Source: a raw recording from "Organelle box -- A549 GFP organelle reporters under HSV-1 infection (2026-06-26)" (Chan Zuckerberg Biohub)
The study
Live A549 human lung adenocarcinoma cells, each well carrying one of six GFP-tagged organelle markers, are left uninfected or infected with mCherry-tagged herpes simplex virus 1 (HSV-1) at MOI 3 and imaged on a spinning-disk confocal.

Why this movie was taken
It is one field of many in a systematic collection, not chosen for what it shows. This is infected well C3; with this marker there are 32 infected fields (wells B3, C3) and 9 uninfected control fields (well A3). Four panels show the same field: top left, GFP-tagged SLC3A2, a plasma membrane marker (maximum projection, which may not span the cells' whole depth); top right, label-free phase, one plane; bottom left, the virus's mCherry, which fills infected cells, one plane; bottom right, Hoechst (DNA), one plane. There are only 7 frames, at 0, 3, 6, 9, 12, 15 and 18 h after virus was added, so cells can move, divide or detach unseen between frames. Scale 0.352 µm per pixel. Fluorescence has fixed contrast and gamma 0.7; the brightest parts can saturate. Bleaching, drift and focus are not corrected.

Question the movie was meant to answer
Do the plasma membrane marker, cell shape, viral mCherry and nuclear DNA stain change over 18 h after HSV-1 is added, and if so when and in which cells?

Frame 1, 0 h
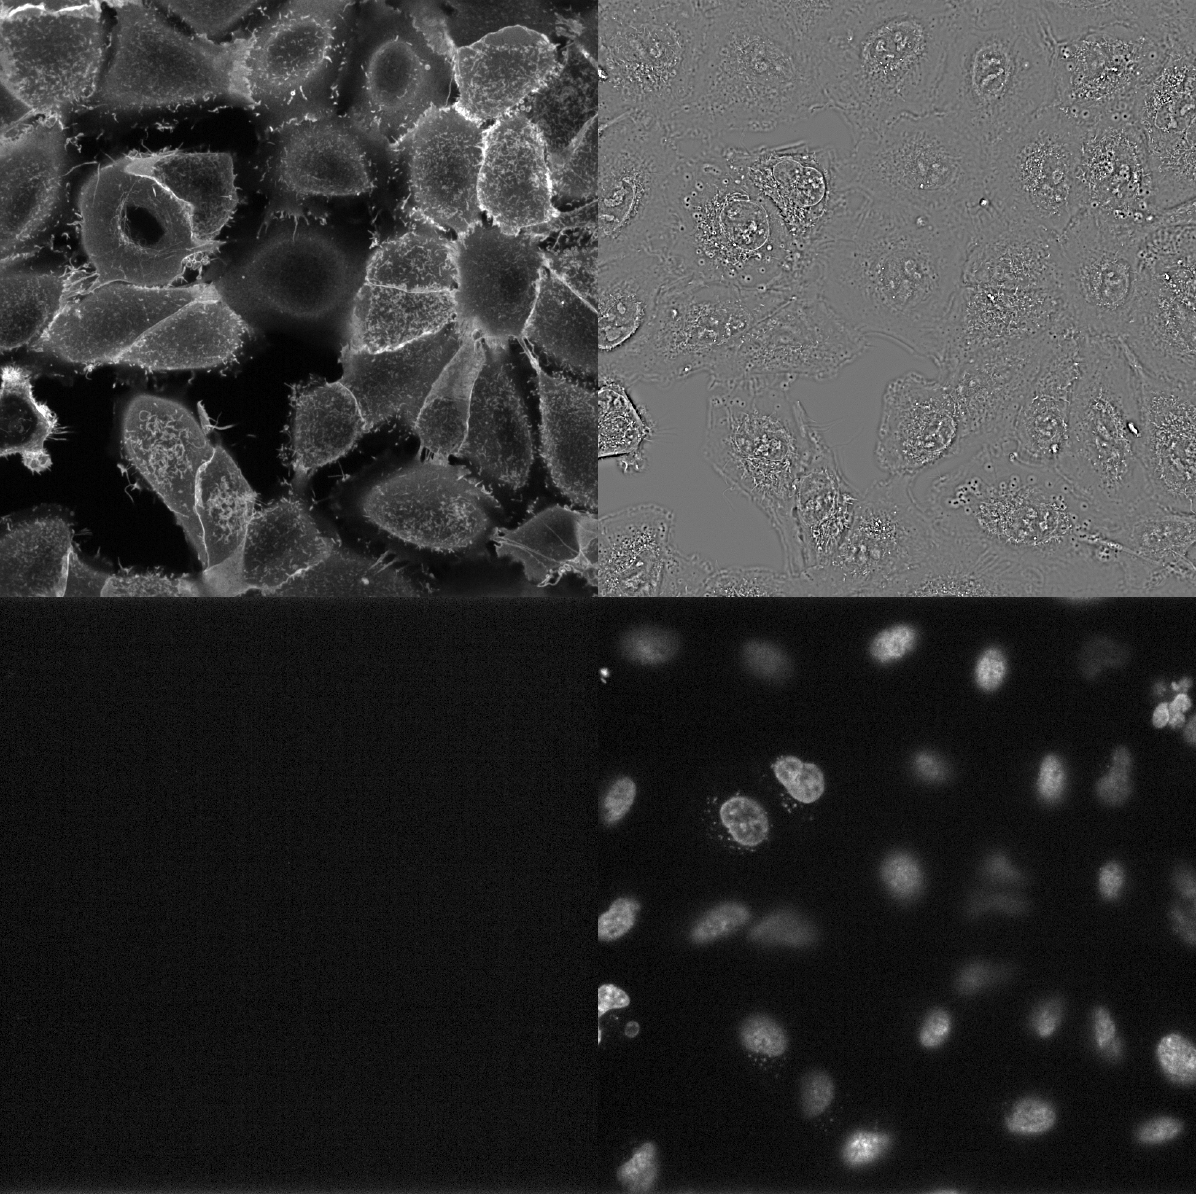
These A549 cells are a flat, dividing lung epithelial line, and at 0 h they show no sign of viral gene expression. SLC3A2 (CD98 heavy chain) is a membrane glycoprotein that partners light chains to exchange amino acids and also associates with β1 integrins, so its GFP tag outlines the cell surface. Here it marks cell–cell contacts, fine spikes at free edges and speckles that are probably microvilli or small ruffles. Its level varies between neighbours, so each cell must be judged against its own start.

From other work, HSV-1 fuses with the membrane or enters by endocytosis, its capsids deliver DNA to the nucleus, and viral genes switch on in a cascade. Replication compartments then displace host chromatin, and cells often round up. At MOI 3 about 95% of cells would receive infectious virus if it were spread randomly, but timing can differ. The empty mCherry panel fits virus that has not yet expressed its reporter; it cannot show which cells have been entered.

Most cells are spread, with oval nuclei and visible nucleoli. A compact, blebbed cell at the left edge and a cluster of lobed DNA bodies near the upper right edge were already abnormal, so virus probably did not cause them. Hoechst dots beside a few nuclei may be mitochondrial DNA or dye in vesicles.

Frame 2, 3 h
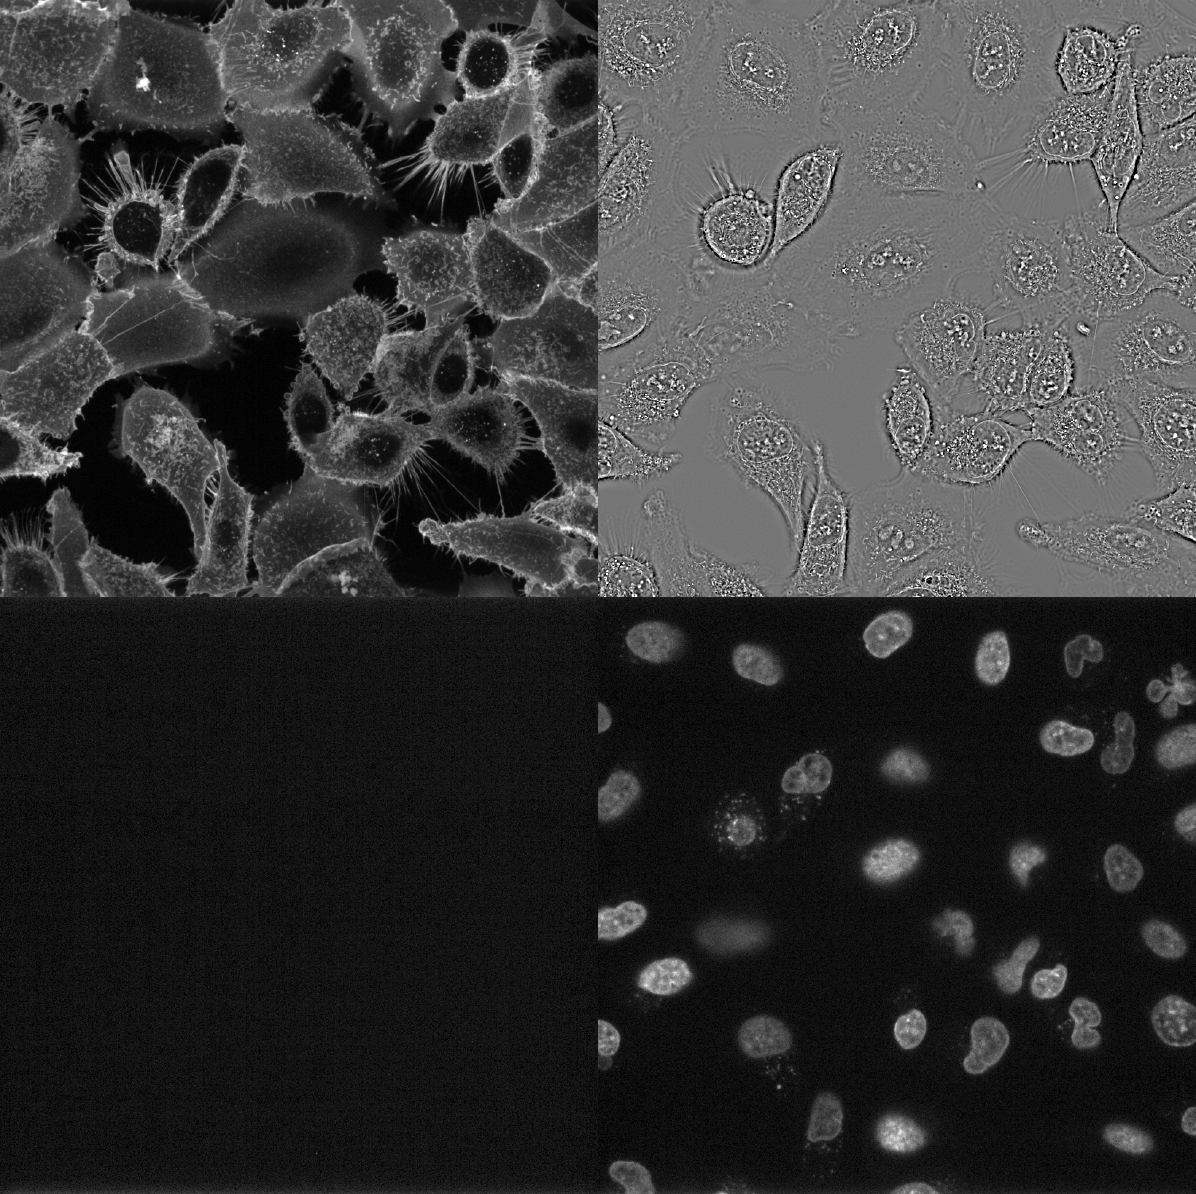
Part of the population is retracting its edges and losing contact with neighbours before any viral mCherry is detectable. Near the upper left, a broad, flat cell has pulled into a ball, leaving long straight SLC3A2-positive fibres, while its neighbour has become a narrow spindle. These are probably retraction fibres, membrane tethers still attached to the substrate as contractility overcomes adhesion. Other cells to the right have shrunk apart with similar fringes, yet many neighbours stay flat. The rounded cell's nucleus has a smaller cross-section but no condensed chromosomes, arguing against mitosis. Dark centres in the SLC3A2 projection probably reflect tall cells whose tops lie outside the stack, not marker loss.

Several nuclei in retracting cells look notched or lobed, perhaps squeezed by the changing cell shape, although sharper focus also exposes their outlines. Exposure to virus is the likelier cause of the retraction than imaging stress: raised cell edges in phase rise about fourfold here and about twofold in fields of both infected wells, whereas cells in three uninfected fields kept spreading over the same 3 h. One control well cannot separate virus from inoculum handling. The left-edge cell now has a tapered process, so its compact shape at 0 h was not fixed.

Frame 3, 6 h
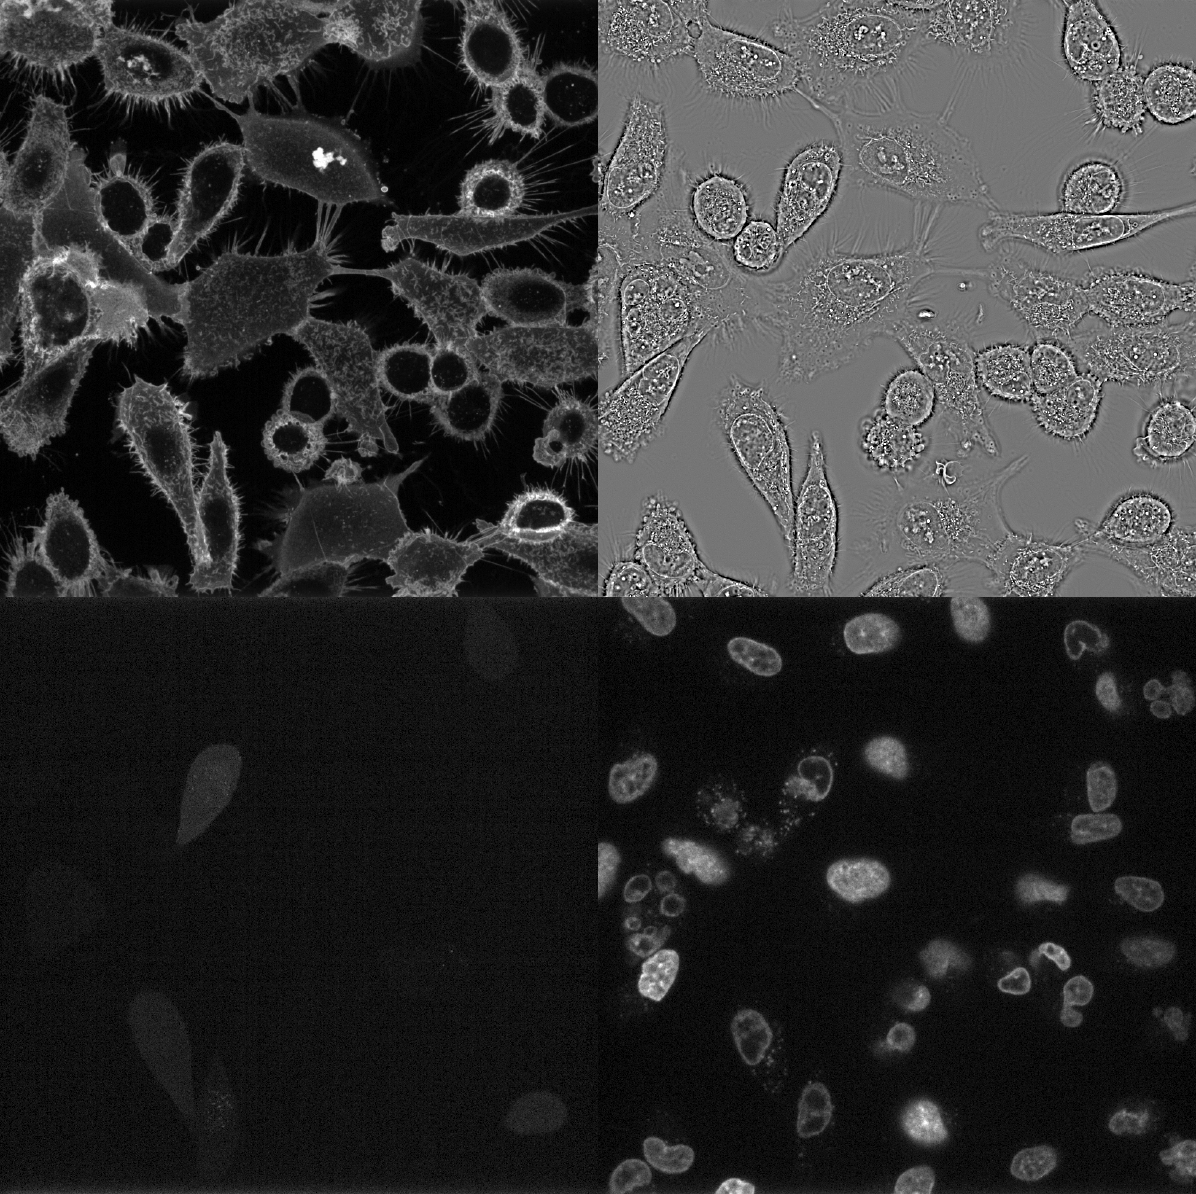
Viral gene expression has now become detectable in a minority of cells, with weak mCherry filling them. The clearest is the upper-left spindle cell, which had already narrowed at 3 h. The club-shaped cell at lower left, a cell near the lower right corner and a few fainter ones also express it. In the spindle this strengthens the link between infection and retraction, but its rounded neighbour and several newly rounded central cells have no clear mCherry. Rounding may precede detectable reporter or have another cause.

Chromatin is changing too: the club-shaped cell's nucleus was filled with Hoechst at 3 h and now has a rim around a dimmer interior, as does the spindle's. This fits replication compartments pushing host chromatin outward, which in infected Vero cells begins around 4 h (PMC6832731), though focus contributes.

Contacts are failing widely: the area covered by cells has fallen by about a quarter since 3 h, leaving spiky cells joined by thin tethers, yet some broad mCherry-dark cells stay flat. SLC3A2 remains on their surfaces, so shape changes without obvious marker loss. A left-edge cell with very faint mCherry contains several small DNA bodies, already hollow-rimmed, whose origin was missed between frames.

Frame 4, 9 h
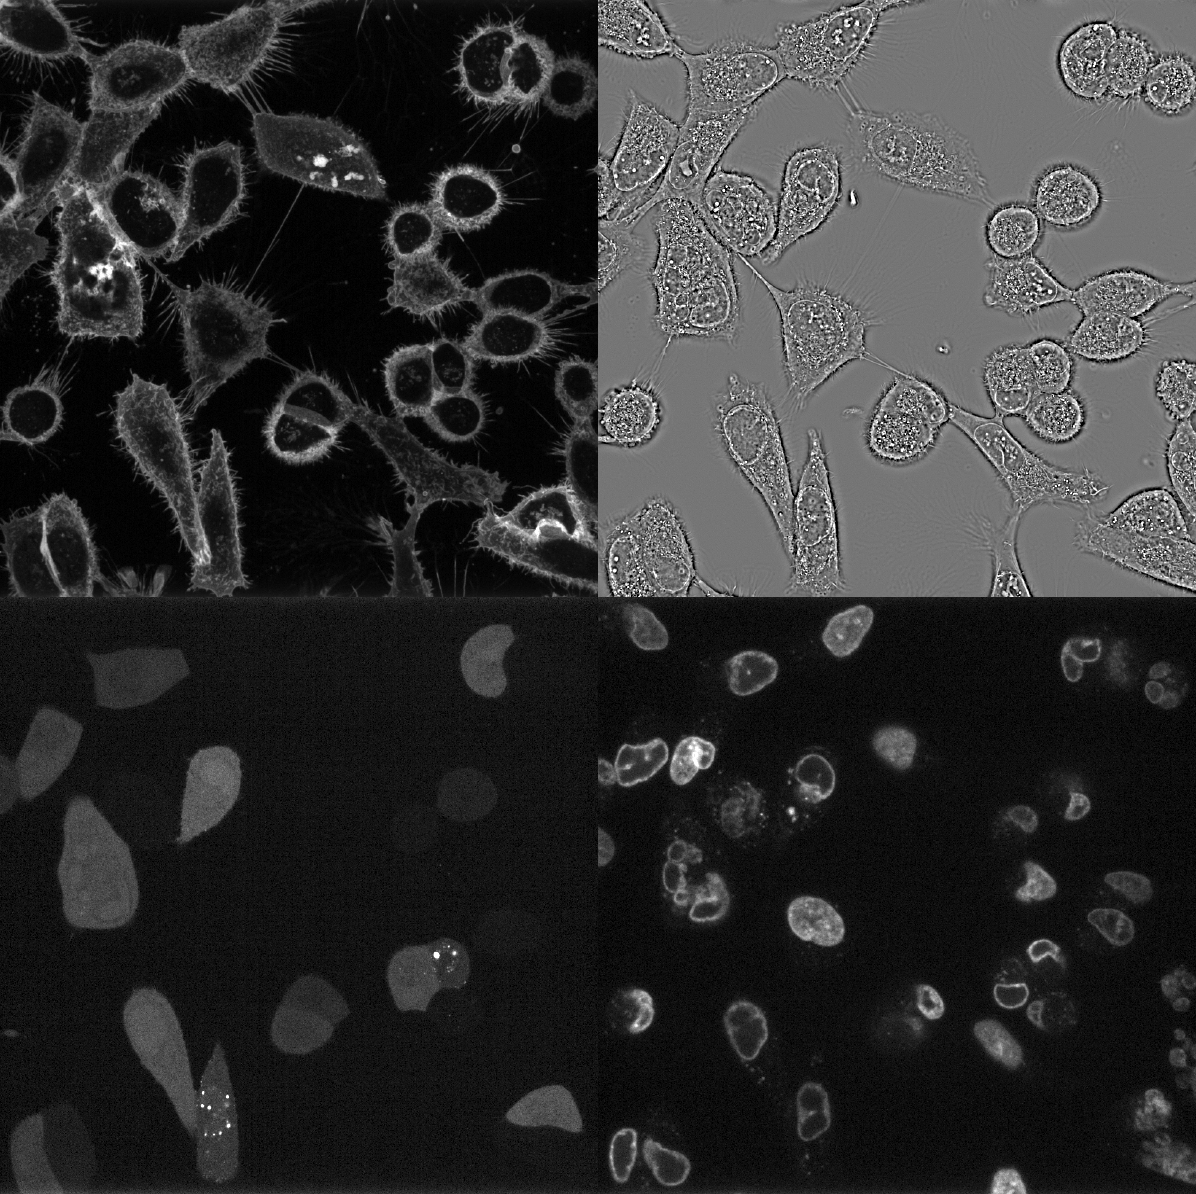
Viral gene expression has spread from a few cells to roughly half the field, and the early expressers have intensified: mCherry is brighter in the spindle and club-shaped cells, and now also fills many cells that were dark at 6 h. Neighbours differ strongly, even within touching pairs, so infection is advancing on separate clocks, perhaps set by genome dose or cell state. Bright mCherry dots in the narrow cell beside the club and in a right-hand cluster could be reporter aggregates or lysosomes.

Many expressing nuclei now show a Hoechst rim around a dim interior, strengthening the case for displaced chromatin. The mCherry-dark central cell keeps a filled nucleus.

That central cell has nonetheless contracted into a tethered triangle, whereas the club-shaped cell has barely changed shape, so contraction and reporter level are not tightly linked. SLC3A2 persists on cell surfaces and at rounded cells' contacts. Its internal patches have scattered in the mCherry-dark upper cell, so this need not be viral. The left-edge cell with several DNA bodies is now clearly mCherry-positive, but those bodies preceded its strong expression.

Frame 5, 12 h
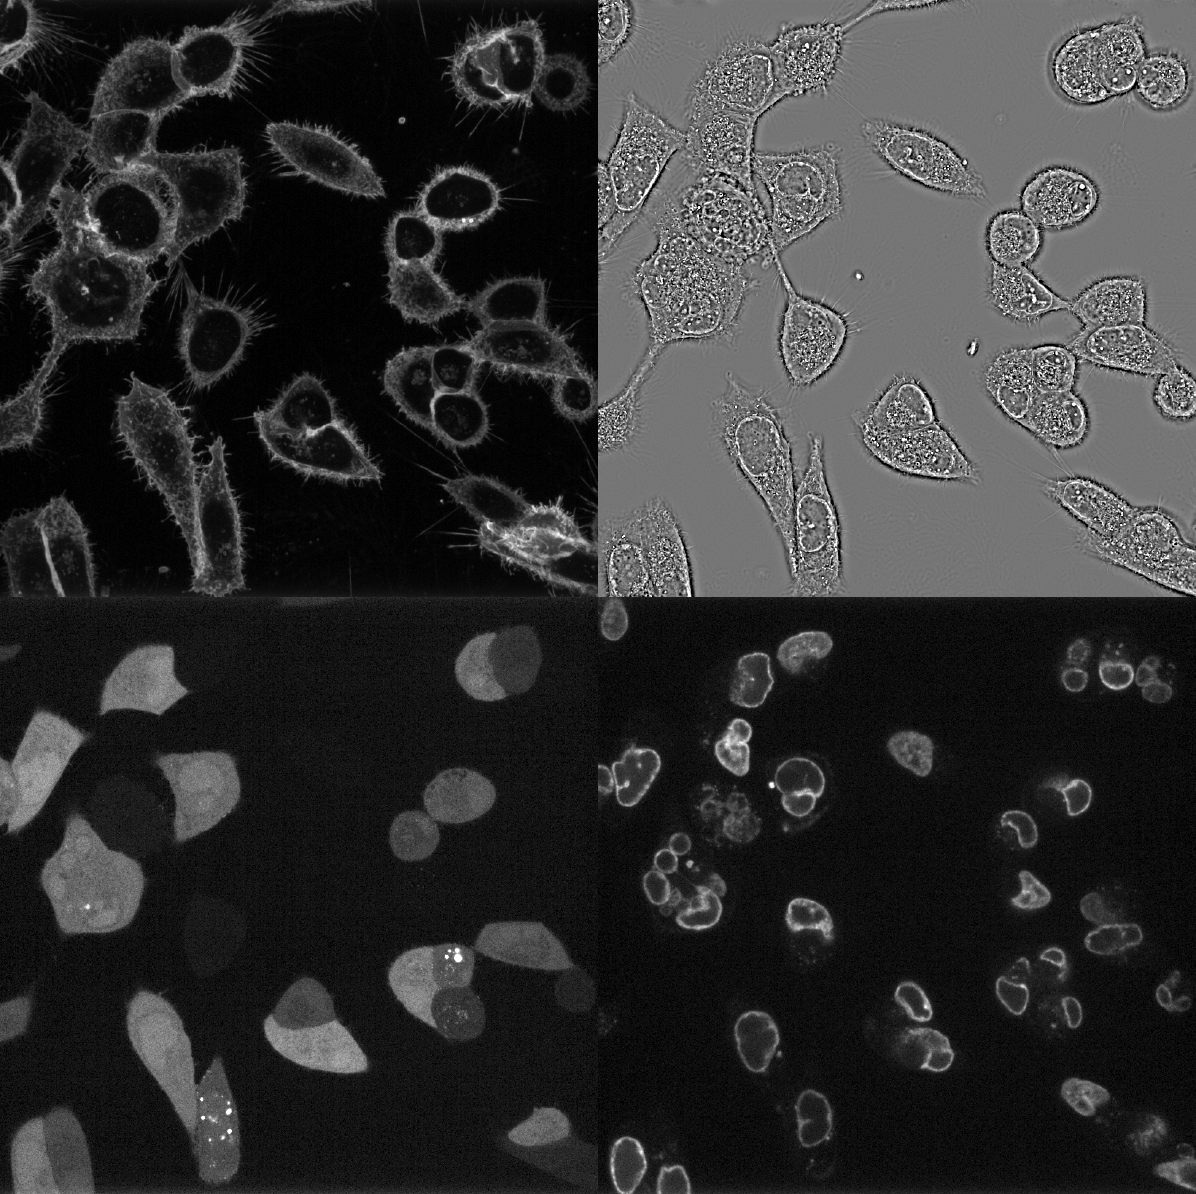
Infection is now catching up in the late cells, and the central cell shows the order. It contracted while mCherry-dark with a filled nucleus. At 12 h it is a smaller teardrop with only faint mCherry, but its Hoechst has withdrawn to one side and a thin rim. Chromatin displacement can therefore be obvious while the reporter is barely detectable, and contraction came earlier still. The two right-hand round cells also rose from very faint to clear mCherry.

Rounding is not one-way: the upper-left spindle cell has broadened into a polygon while expressing mCherry, and the rounded lower-central pair has flattened and tapered, its lower cell much brighter. Adhesion machinery evidently still works in these infected cells.

SLC3A2 stays on cell surfaces, but bright internal patches have largely gone from the left-edge cell and from the narrowing, still mCherry-dark upper cell, so their loss cannot be assigned to infection. The left-edge cell's DNA bodies keep their hollow rims. The round, mCherry-dark cell below it has re-spread since 9 h, become mCherry-positive and is joined to it by a membrane neck 6–8 µm wide, where at 9 h there were only thin tethers.

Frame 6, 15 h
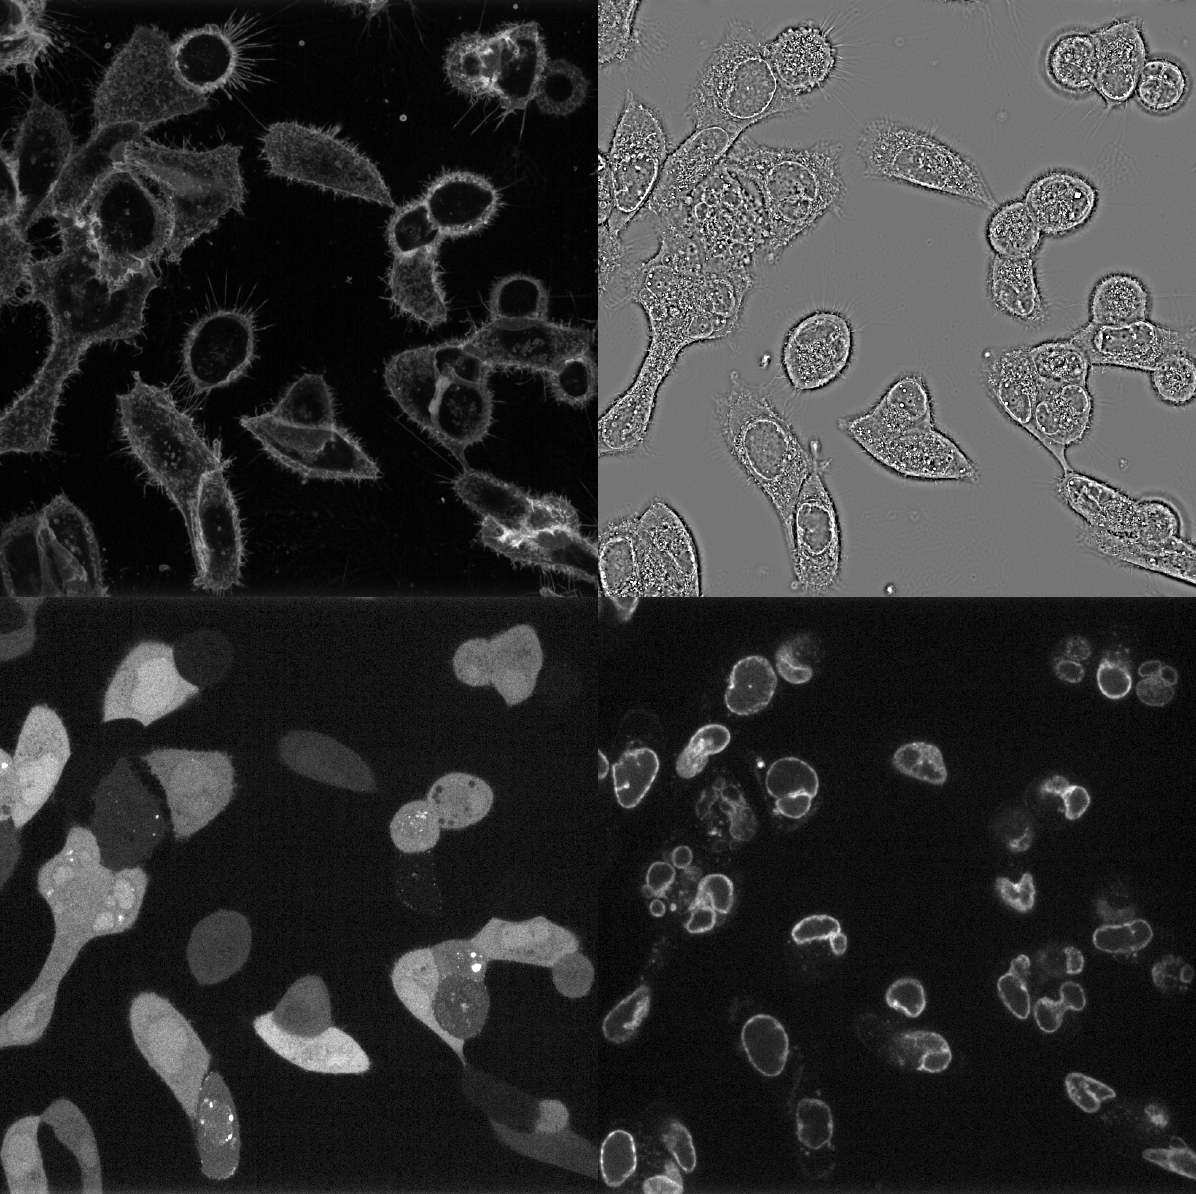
Most of the remaining dark cells are entering infection, but not all. The upper spindle-shaped cell shows clear mCherry for the first time, the central cell brightens as it detaches into an oval, and the round cell near the top left becomes faintly positive as its filled nucleus turns into a Hoechst crescent. The spindle cell therefore no longer serves as an uninfected comparison for the loss of internal SLC3A2 patches. One elongated cell wedged among bright neighbours in the upper-left cluster stays near background, with a lobed nucleus still bright inside. To the right, another polygonal cell has rounded while mCherry-dark, again contracting before detectable reporter.

The multinucleate cell's neck to the lower cell has widened to about 13 µm. mCherry runs evenly through it and the lower cell, dimmer at 12 h, now matches its partner, with no SLC3A2 boundary across it. This probably reflects shared cytoplasm, perhaps virus-driven fusion, although independent infection of the lower cell is possible.

In this cell and the bright one at upper left, mCherry is now stronger in nuclei than cytoplasm, suggesting nuclear accumulation of the reporter. SLC3A2 still marks the outer surfaces, but its rim signal is about 15% lower than at 12 h.

